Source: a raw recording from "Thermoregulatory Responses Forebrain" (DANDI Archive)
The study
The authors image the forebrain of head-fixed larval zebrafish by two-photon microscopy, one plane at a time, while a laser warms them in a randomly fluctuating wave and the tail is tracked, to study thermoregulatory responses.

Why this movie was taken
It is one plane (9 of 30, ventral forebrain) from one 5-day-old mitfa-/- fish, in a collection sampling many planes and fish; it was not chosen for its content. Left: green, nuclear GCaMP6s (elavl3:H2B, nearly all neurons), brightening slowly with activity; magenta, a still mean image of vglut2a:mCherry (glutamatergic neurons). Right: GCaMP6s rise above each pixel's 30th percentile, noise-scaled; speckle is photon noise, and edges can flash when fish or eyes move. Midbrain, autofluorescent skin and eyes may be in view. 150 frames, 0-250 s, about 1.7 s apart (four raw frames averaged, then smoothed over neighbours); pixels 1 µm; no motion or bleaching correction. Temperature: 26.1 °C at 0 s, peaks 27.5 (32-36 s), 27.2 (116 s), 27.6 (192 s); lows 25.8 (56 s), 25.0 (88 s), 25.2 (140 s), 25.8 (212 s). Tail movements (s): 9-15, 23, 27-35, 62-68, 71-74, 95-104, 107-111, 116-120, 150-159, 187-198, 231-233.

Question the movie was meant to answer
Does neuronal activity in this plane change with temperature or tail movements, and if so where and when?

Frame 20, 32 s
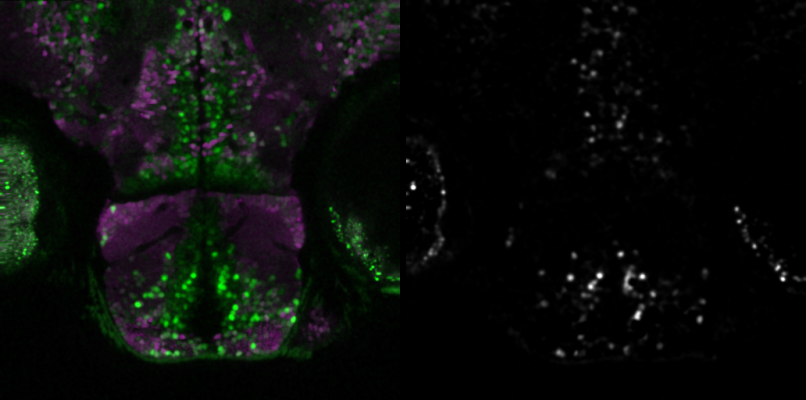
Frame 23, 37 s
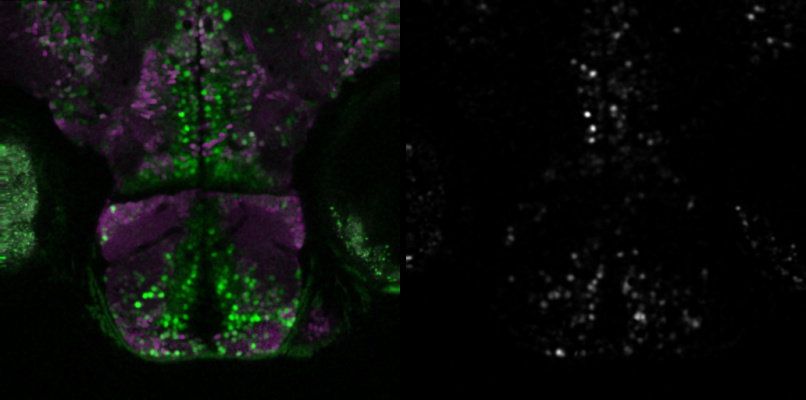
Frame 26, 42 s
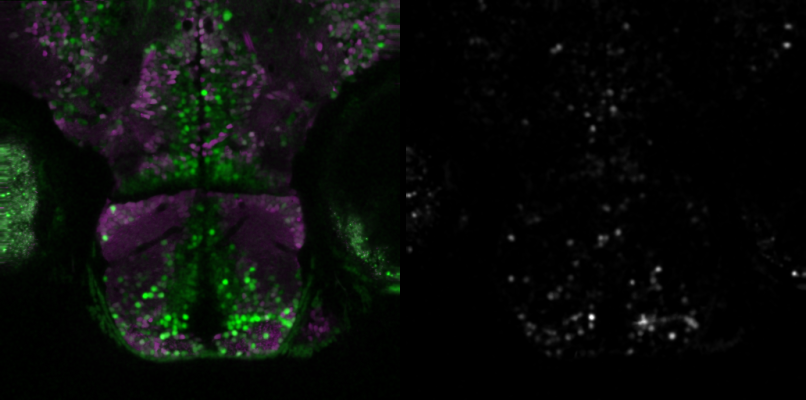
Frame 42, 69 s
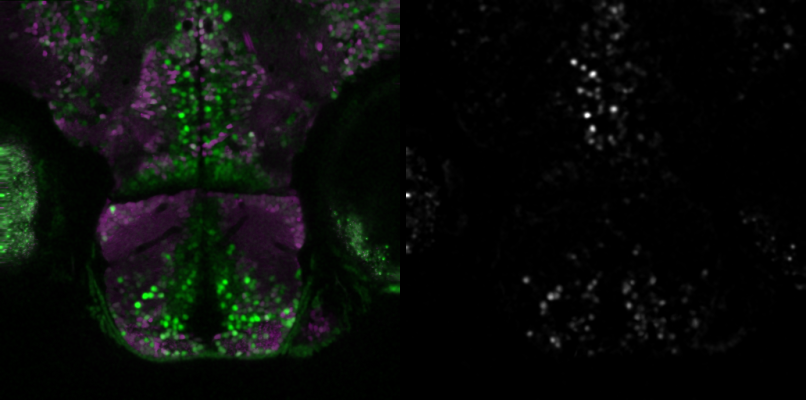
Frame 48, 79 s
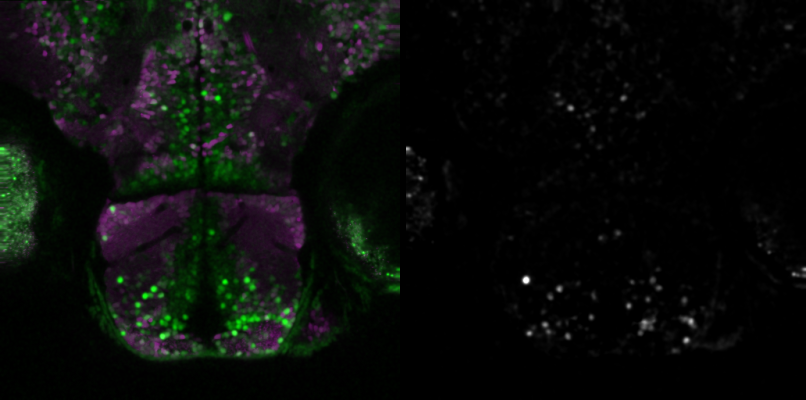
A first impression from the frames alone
The same diencephalic ensemble bursts in long bouts, usually near their end, and hardly in short ones. The same row of cells is bright at about 35, 69-70, 99 and 198 s, and the group also bursts at about 15 and 159 s. In the 62-68 s and 150-159 s bouts it is faint early and bright at the end, whereas in the 95-104 s bout it is up by 97 s. Short bouts (71-74, 107-111, 116-120, 231-233 s) give little. This may be a signal that accumulates over swimming, or a stop, fatigue or arousal signal. Refractoriness after a previous burst and the falling temperature at several bout ends are competing explanations.

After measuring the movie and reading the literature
Swim-linked deep-brain cells with variable timing
In one young zebrafish, a group of 25 deep-brain neurons flares during long tail movements, and in 2 of 6 long movements most of the responding cells start several seconds late, but the recording cannot tell a slowly building signal from a change in what the tail is doing.

The test that would settle the cause, burst onset against tail vigour, cannot be run because the file gives only start and end times. What follows is about timing, not mechanism.

An ensemble of 25 diencephalic ROIs on both sides of the midline, mostly mCherry-poor, rises together in 6 of 6 movements of 6 s or longer and weakly in 5 of 5 of 4 s or less. Nuclei change several-fold while the brain drifts about a pixel in all, so motion does not make the bursts. Amplitude follows duration over eleven movements (rho 0.89), but this is a split between short and long ones: within the six long ones it is not detectable (0.35, p = 0.49).

A plain tail regressor predicts left-out movements as well as any alternative tested (0.60; ramp 0.57; end-only 0.21; temperature 0.05). Slow nuclear GCaMP driven evenly would itself peak near the end, so the first reader's 'usually near their end' is largely expected from the indicator.

A real delay remains in part. Against the even-drive expectation of about 3 s, more than 1 s late were 0 of 19, 19 of 25, 20 of 24, 0 of 23, 19 of 20 and 23 of 25 responding cells in the six long movements. Only the last two are clearly late, with half-rise at 6.4 and 8.2 s. This survives choosing cells without the tested movement (16 of 16 and 21 of 22). Symmetric averaging and smoothing could not delay onset that far.

The comparison with other cells is weaker than it looks. Other movement-correlated diencephalic cells rise at about 3 s in those two movements, but they may be following warming: only 0 and 2 cells remain once temperature-related cells are removed, with median 5.1 s.

Variable timing argues against a timer or stop signal: the 95 s burst begins at once and peaks 5 s early. Refractoriness fails at 231 s, after 33 s of rest. Cooling fails as sole cause because two bursts occur in warming. A change in movement kind part-way through is most likely, by inference; eye movement fits at 194 s but not at 62 or 95 s.

Four of four other fish have movement-linked diencephalic cells; none moves for longer than 4 s, and in two, movements of about a second evoke large bursts.

Swim-linked diencephalic bursting that skips episodes and varies in onset is published for dopaminergic diencephalospinal neurons (PMC4331284). What is left as new is a multi-second delay in 2 of 6 long movements of one fish, not found in the passages read. No source paper was found.

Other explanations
ACCUMULATION OVER SWIMMING (about 14%). For: late in 2 of 6 long bouts, modestly in 2 more; small in 5 of 5 short ones; ramp (0.57) nearly equals constant (0.60). Against: half-rise ranges from 1.7 to 8.2 s, so no fixed waiting time; the 9 s bout at 95 s starts at once (0 of 23 cells late). Accumulation weighted by vigour is not excluded.

STOP OR FATIGUE SIGNAL AT BOUT END (about 4%). For: 4 of 6 long-bout peaks fall within 1 s of the end. Against: constant drive does this too; end-only CV 0.21; the 95-104 s burst peaks 5 s before the end.

REFRACTORINESS (about 4%). For: the three short bouts at 71, 107 and 116 s follow activity and are small. Against: 231-233 s follows 33 s of rest and is still small (0.26); a 20 s recovery term lowers CV to 0.42; amplitude v gap rho 0.36, p = 0.28; latency v gap rho +0.54, p = 0.27, n = 6.

TEMPERATURE OR COOLING (about 10%). For: slope at bout end v amplitude rho -0.54, p = 0.09; latency v starting temperature rho 0.67, p = 0.15, n = 6; the largest burst comes in cooling; tail and temperature regressors overlap (r 0.41). Against: temperature-only CV 0.05, cooling-only -0.04, adding cooling to movement 0.56; bursts at 99 and 159 s come as it warms. Temperature could still set the kind of movement.

MOTION, FOCUS, AVERAGING OR DISPLAY ARTEFACT (about 3%). Drift is about 1 px in all and saturation at most 0.05% of pixels. Four-frame averaging and 1-2-1 smoothing are symmetric, blurring timing by about 2-3 s but unable to delay onset by 3-4.6 s. Slow GCaMP plus averaging can produce the peaks near bout end. The plane is a single optical section, so no projection is involved. Traces used the undivided left panel with gamma undone, not the normalised right panel.

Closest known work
NEAREST, opened passages: PMC4331284 (Jay et al. 2015). Dopaminergic diencephalospinal neurons burst with fictive swimming; 96% (43 of 45) of bursts coincide with swimming, 39% (28 of 71) of beat episodes have no burst, and onset may precede or follow movement. Same: diencephalic, swim-linked, not in every movement, variable onset. Differs: identified cells by electrophysiology, delays of about 0.1 s, bursts of about 0.5 s, burst presence unrelated to episode duration; cell identity here is unknown. Left as new: a multi-second delay inside a long movement, in 2 of 6 movements of one fish.
PMC5868122 (opened passages): cites Jay 2015 and Reinig 2017 for movement and sensory tuning of these cells; no bout-length analysis seen.
PMC12393609 (opened passages): about 20,000 tail-associated neurons brain-wide, including hypothalamic and preoptic groups; no within-bout delay in those passages.
PMC10545542 (opened passages): mesencephalic locomotor activity follows vigour, medullary cells encode duration, swims and struggles can follow each other in one bout; different region, supports the vigour reading.
PMC10942351 (opened passages): pre-motor populations, before movement rather than late in it.
PMC13719168 (opened passages): anatomy of diencephalic spinal-projecting cells.
PMC13121368 (opened passages): activity mapping in free larvae; not close.

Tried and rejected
NOT RUN, data absent: tail vigour or kinematics; evoked movements of set length at constant temperature; the other planes of this fish; long movements in another fish.
Rejected: fixed accumulation time; end-locked firing (CV 0.21); temperature or cooling alone (0.05, -0.04); a recovery term (0.42).
A stable firing order among cells was not found (mean latency rank r 0.09).
My earlier claim that other motor cells in the same frames rule the delay specific to this ensemble is withdrawn: comparison cells weakly related to temperature number 0 and 2. At 62-68 s the ensemble did not differ from comparison cells (p 0.21), and at 95-104 s it was earlier (1.7 v 2.6 s).
Cells within a fish are not independent, so cell-level p values do not count as replicates; the replicate is the movement.
Checks ended in a script error after partial output and were rerun as 18 and 29.
A cluster active at 80-88 s coincides with a large registration residual and was not treated as neural.
ROIs with r > 0.5 to the tail regressor: 34 of 142 (main), 89 of 256, 11 of 132, 18 of 119 in diencephalic regions and 51 of 412 in the dorsal plane, all ROIs pooled. Circular-shift means were 0.3-2.1, but one shift reached 15 in the one-movement movie and 13 in the dorsal one.

